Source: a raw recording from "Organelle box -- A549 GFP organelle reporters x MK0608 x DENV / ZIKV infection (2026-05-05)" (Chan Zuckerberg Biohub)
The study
Live human A549 lung adenocarcinoma cells carry one GFP organelle marker and one mCherry virus reporter per well. Wells receive MK-0608, which blocks viral genome replication, or its solvent DMSO, with no infection or with dengue (DENV) or Zika virus matching the reporter.

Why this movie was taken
It is one of 16 fields from well C3, uninfected with 30 µM MK-0608; uninfected DMSO fields (well C2) are the vehicle comparison. Top left: GFP-TOMM20, mitochondrial outer membrane. Top right: label-free phase, one plane. Bottom left: mCherry pAL40, a DENV infection sensor; from general knowledge, such sensors are anchored in the endoplasmic reticulum and move into the nucleus once cut by viral protease. No virus was added here. Bottom right: merge, GFP green, mCherry magenta. Spinning-disk confocal, 0.353 µm per pixel; only 4 frames, at 0, 6, 12 and 18 h after the first. Cells can move, divide or detach unseen between frames. GFP is a maximum projection that may not span the cells' whole depth; gamma is 0.7 and the brightest parts can saturate. No bleaching, drift or focus correction. Drug timing is not given. Fields may overlap. The recording was not chosen for its content and may be uneventful.

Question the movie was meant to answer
Without virus but with MK-0608, do mitochondrial shape and distribution, sensor signal, or cell number and appearance change over 18 h, and if so how?

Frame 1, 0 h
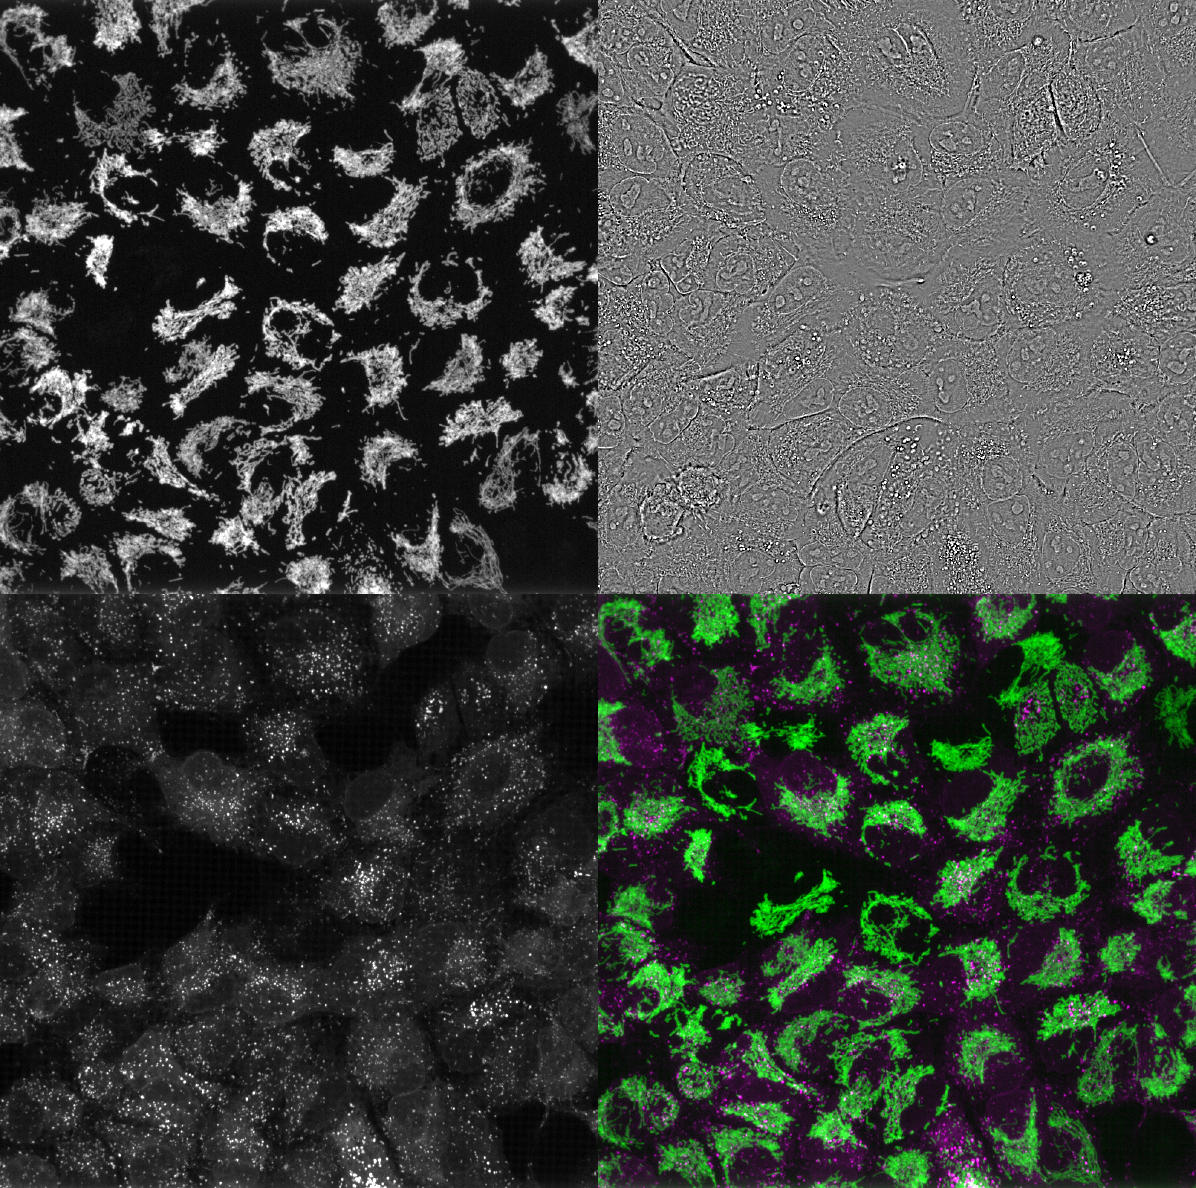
These A549 cells form a nearly continuous epithelial sheet that is still proliferating, and each cell spreads its mitochondria along microtubules and balances their fusion against fission. GFP-TOMM20, in the outer membrane, reports the outcome: most cells hold tubular networks, packed into a crescent on one side of the nucleus or a ring around it, with a few short fragments toward the edge. One cell near the lower border has mostly short, scattered pieces, so stress or fission already varies between cells.

MK-0608 is a nucleoside analogue; once phosphorylated by the cell, it stops the viral polymerase extending RNA. With no virus here, the test is of the host. Related 2'-C-methyl ribonucleotides can be used by mitochondrial RNA polymerase and halt it in vitro (PMC3499576), making mitochondria a sensible place to look for toxicity.

The pAL40 sensor has no viral protease to cut it, and most nuclei do not stand out, though a few carry a faint haze that sets the baseline. Its bright perinuclear puncta are probably mCherry accumulating in lysosomes, where it resists degradation. Some cells with mitochondria show almost no sensor, so expression is uneven.

Phase shows mostly flat, attached cells with clear nucleoli and, in some, vesicles or droplets. Two closely apposed cells with matching networks, and a second, more rounded pair near the lower left, are probably recent sisters. A nucleus near the upper left lacks nucleoli and is filled with rope-like texture, probably chromatin condensing in prophase.

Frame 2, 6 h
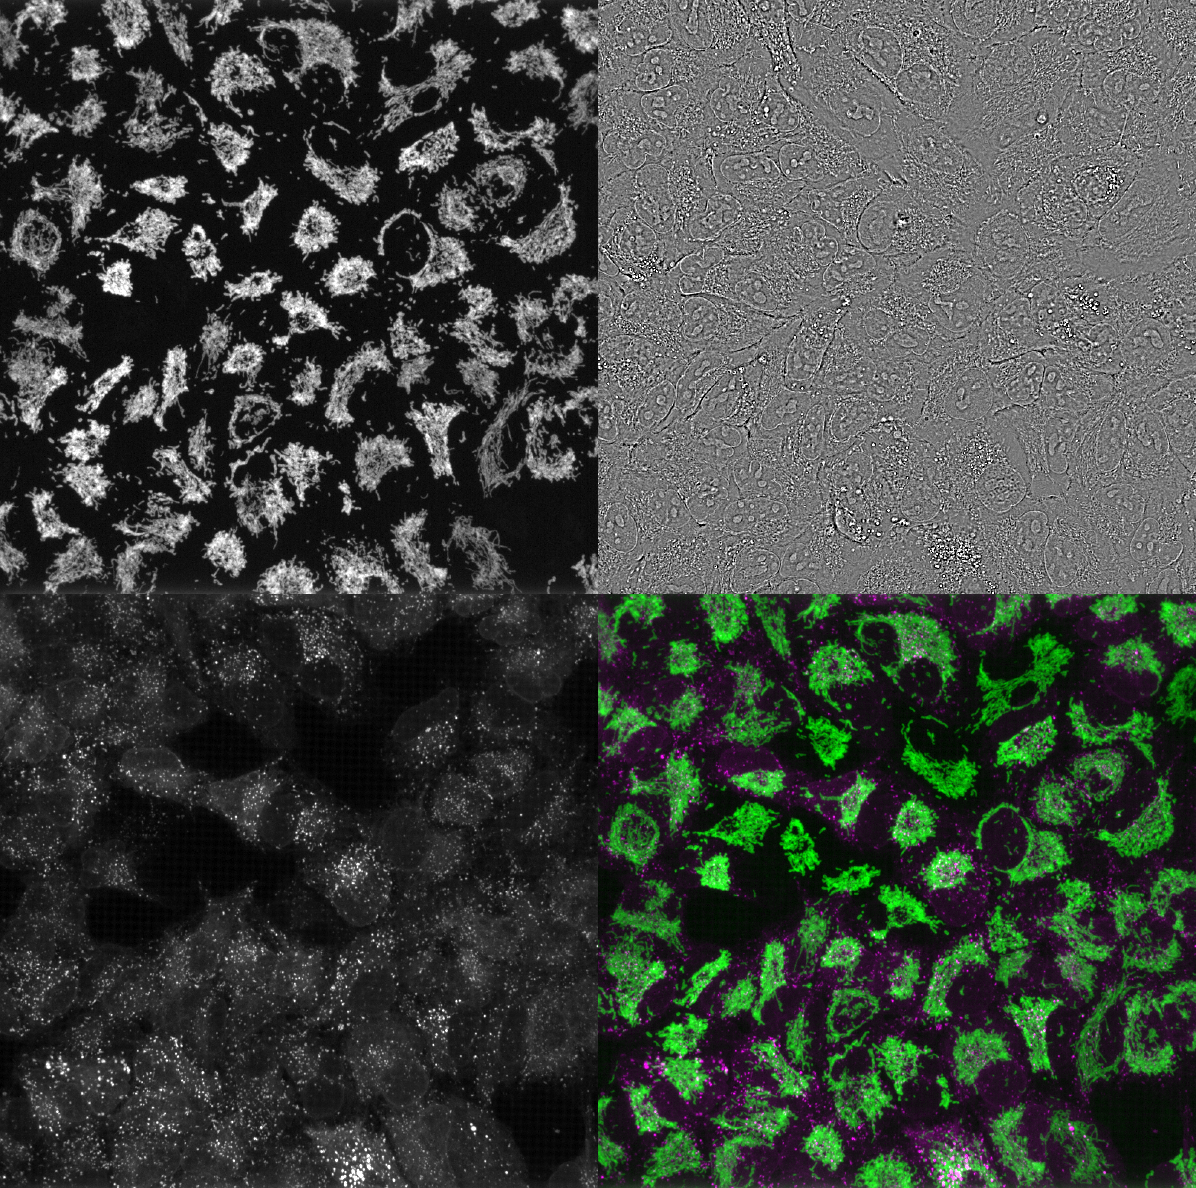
The sheet is growing more crowded without clear signs of distress. More separate, compact mitochondrial networks share the same area, roughly 10 to 20% more than at 0 h, many of them smaller than before. Division probably contributes: where one cell with a ring of mitochondria and a cluster of vesicles beside its nucleus lay, near the upper right, two smaller, closely apposed cells now sit, one of them still next to such a cluster. No condensed chromosomes are clear at this moment, and migration into the field could add to the rise. Cells have shifted enough that most cannot be paired across the gap.

Fusion still keeps pace with fission: most networks remain tubular, and one, already dim at 0 h, stretches long, loosely bundled tubules beside a nucleus. The tighter packing probably reflects less spread area per cell rather than collapse. The fragmented cell near the lower border, recognisable by its bright sensor puncta, now shows a dense network too; the earlier view, cut by the field edge, probably overstated its fragmentation.

The sensor has not moved into nuclei. Its puncta are somewhat dimmer, through turnover or bleaching, while the diffuse sensor is not. DMSO fields show similar dimming over this interval, so the drug is not needed to explain it. Nucleoli remain distinct, giving no obvious hint of blocked ribosomal RNA synthesis.

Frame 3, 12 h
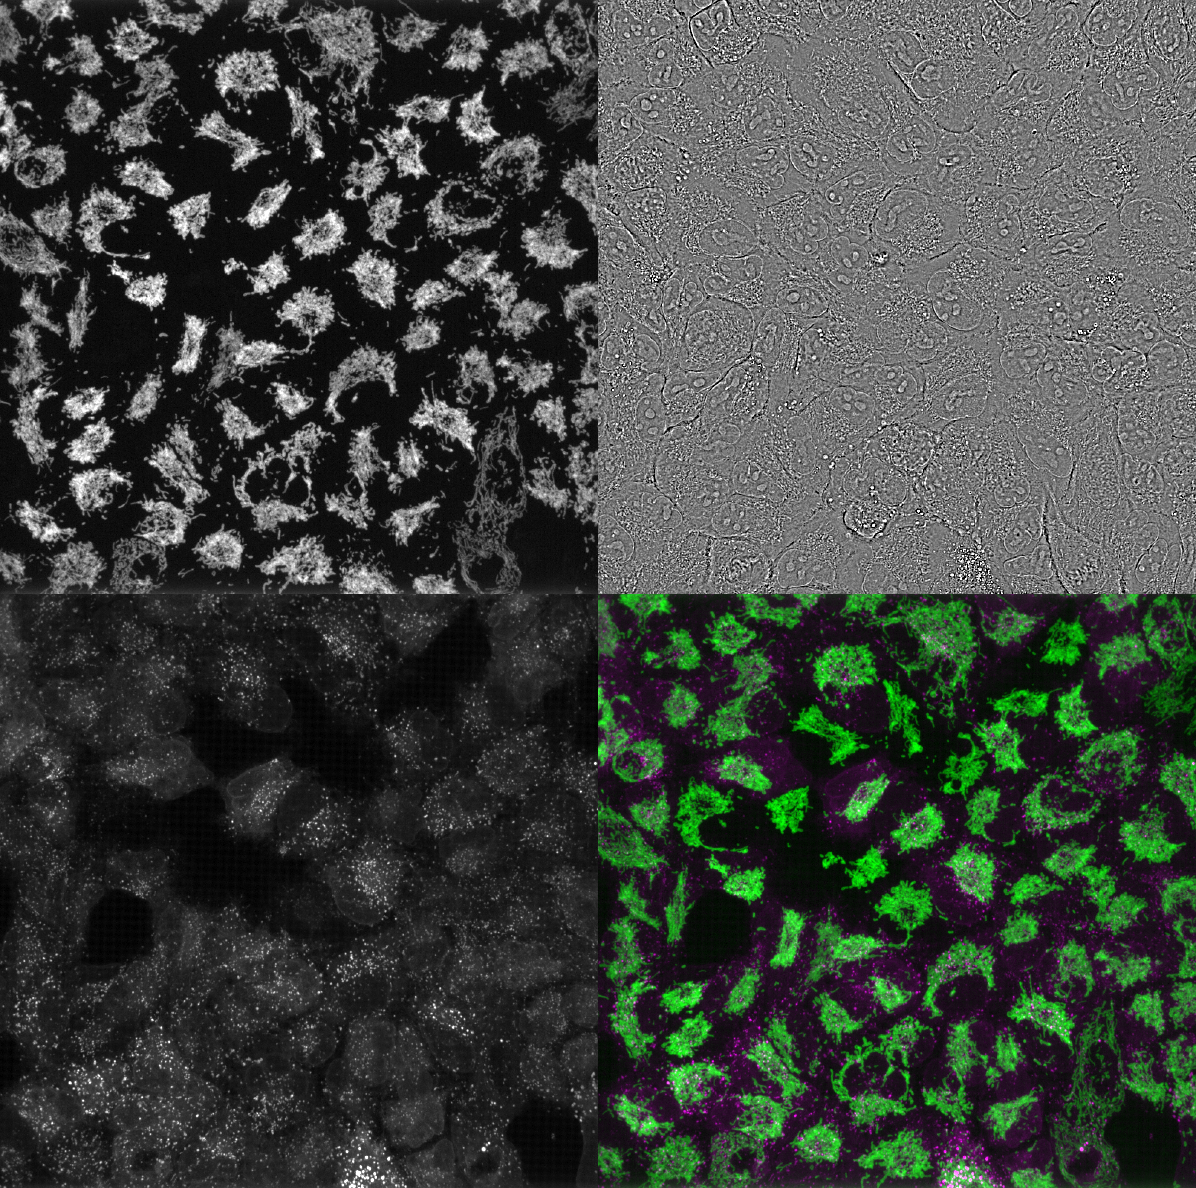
The sheet is dividing: two cells are caught in mitosis. One near the lower left and one near the lower right, next to the sensor-free patch, have lost their nuclear outline and nucleoli, and phase shows condensed chromosomes gathered in a band, as in prometaphase or metaphase. The sensor falls to less than half its surrounding level over the chromosomes, as expected if condensed chromatin excludes it, and mitochondria are displaced around them. Thus 30 µM MK-0608 has not stopped these cells entering mitosis. Neither has rounded up much, so mitosis is easy to miss in this sheet.

The lower-right mitotic cell and its neighbour are probably the dim, loosely bundled pair seen before. Their mitochondria spread in open nets; in the mitotic cell the central space holds chromosomes. Its tubules remain fairly long, although fission usually rises in mitosis (PMC8595210). Nearby cells keep dense, compact networks, which argues against a uniform MK-0608 effect. In a vesicle-rich region another network has gaps that match pale nuclear outlines in phase, so mitochondria there are probably wrapped around nuclei rather than displaced by vesicles.

Crowding rises little further, and there is no wave of detachment. Phase shows cells even where both labels are absent, so counting networks underestimates cell number.

The sensor still does not accumulate in interphase nuclei, as expected without viral protease. Its puncta are again somewhat dimmer overall, with bleaching and turnover unresolved. Nucleoli remain distinct in interphase cells.

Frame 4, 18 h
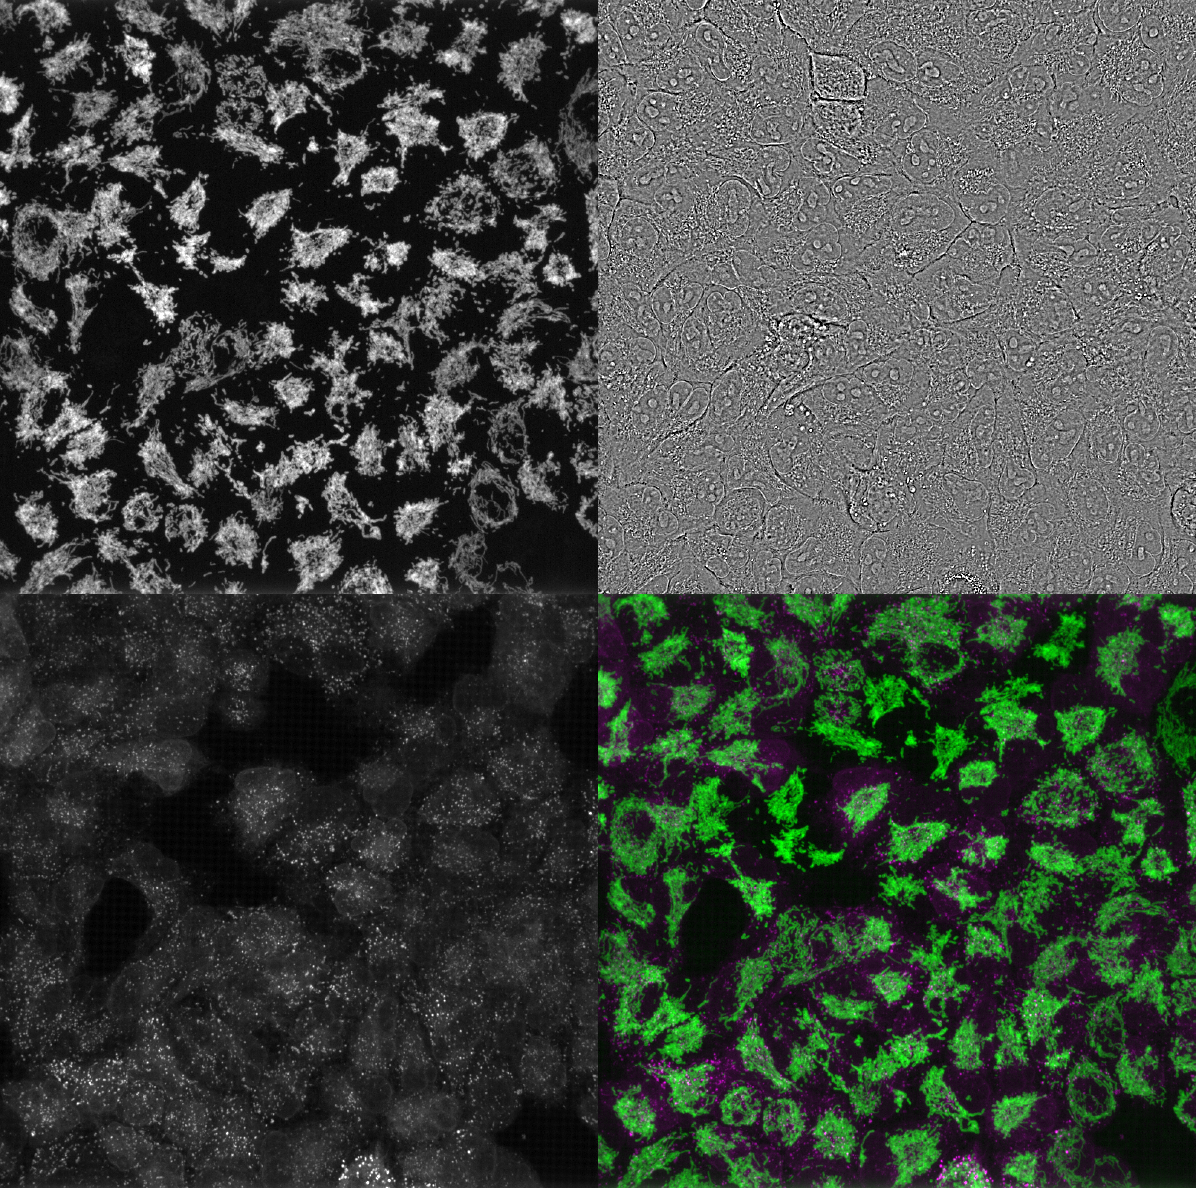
The sheet remains alive and becomes more crowded again, with roughly 10 to 15% more separate networks than at 12 h and no shared mitochondrial collapse. The dim, open nets near the lower right now form three domains where a mitotic cell and its neighbour lay. Two daughters plus the neighbour is the likely reading, though the six-hour gap hides the division itself. Near the lower left, two similar rounded cells with mitochondria spread over and around their centres lie close to where the other mitotic cell was, and are probably its daughters.

Near the upper border, two adjoining cells are compact and sharply outlined in phase, with granular, dim mitochondria and sensor puncta clustered alike in each. This symmetry and the similar pairs at 0 h favour new sisters still flattening over stressed cells retracting. Left of centre, loose, separate tubules lie beneath a raised, granular cell or pair, so this opening probably also involves rounding rather than flattening, while compact networks persist around it. This mix suggests differences in cell-cycle stage, spreading and TOMM20 expression more than a uniform drug effect. The gapped network around nuclei in the vesicle-rich region is no longer recognisable.

The sensor stays out of nuclei and its puncta dim further, to about two thirds of their 0 h contrast. Over 18 h there is no widespread toxicity. DMSO fields dim similarly and show no clear difference in mitochondrial shape, but they start sparser, so a modest slowing of growth cannot be excluded.

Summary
These A549 cells place their mitochondria by microtubule transport and shape them by balancing fusion against fission; GFP-TOMM20 shows the result. At 0 h most cells hold tubular networks in perinuclear crescents or rings, and paired, partly rounded cells suggest recent division. By 6 h more, often smaller, networks share the field, probably through division with some migration. Packing rises little by 12 h, when two cells are in mitosis: chromosomes gather in a band, the nuclear outline is gone, and sensor and mitochondria are excluded from the chromosomes. By 18 h network number has risen again. Three dim nets lie where a mitotic cell and its neighbour were, and likely daughter pairs sit near the lower left and upper border. Looser tubules left of centre lie beneath a raised, granular cell or pair, while compact networks persist around them. The sheet stays attached, with distinct nucleoli in interphase cells. The pAL40 sensor, with no viral protease to cut it, never accumulates in nuclei. Its perinuclear puncta, probably lysosomal mCherry, dim gradually while the diffuse sensor does not.

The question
Mitochondria become more compact in many cells, as crowding reduces network area, and more open in a few, several of them mitotic or probably just divided; there is no uniform fragmentation, swelling or collapse (0 to 18 h). Sensor puncta lose about a third of their contrast, but their location does not change; three DMSO fields lose 22 to 36%, so the drug is not needed to explain it. Turnover, dilution by growth and bleaching remain possible. Separate networks rise by about 20 to 35% here, and by roughly 20 to 55% across three MK-0608 fields against 25 to 60% across three DMSO fields. The DMSO fields start sparser with open space, unlabelled cells are missed, touching networks merge, and fields of one well are not independent, so this does not establish slower growth. Mitochondrial segment length is similar in both wells and changes little. Thus 30 µM MK-0608 causes no obvious widespread toxicity here and does not prevent entry into mitosis. Modestly slower growth or reduced respiration could be missed, and dosing time is unknown.

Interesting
First, sensor-poor cells form contiguous patches in all four frames, and several still carry TOMM20. Related cells may have silenced or lost the reporter, leaving gaps in infection detection. The pattern is clear, the cause moderately likely; lineage tracking, sorting and reporter-copy PCR would test it.

Second, the mitotic cell near the lower right keeps fairly long tubules around its chromosomes at 12 h, although mitotic kinases usually drive mitochondrial fission (PMC8595210). It and its neighbour were already dimmer in TOMM20 than most cells at 0 h, so mitosis did not create that difference. Fission may be incomplete in these flat mitotic cells, or the cell may be early in mitosis. I am unsure; imaging every few minutes with a chromatin marker and phospho-DRP1 staining, in drug and DMSO wells, would separate these.

Third, the cell at the lower border with the brightest sensor puncta is also packed with phase granules, recognisable from 0 to 12 h and at the field edge at 18 h. Its granules could be enlarged lysosomes collecting mCherry, lipid droplets, or multilamellar bodies, which A549 can form in long culture (PMC5085087). Granules across the field show no lasting decline. Confidence is low; LAMP1 and neutral-lipid staining with phase z-stacks would test it.

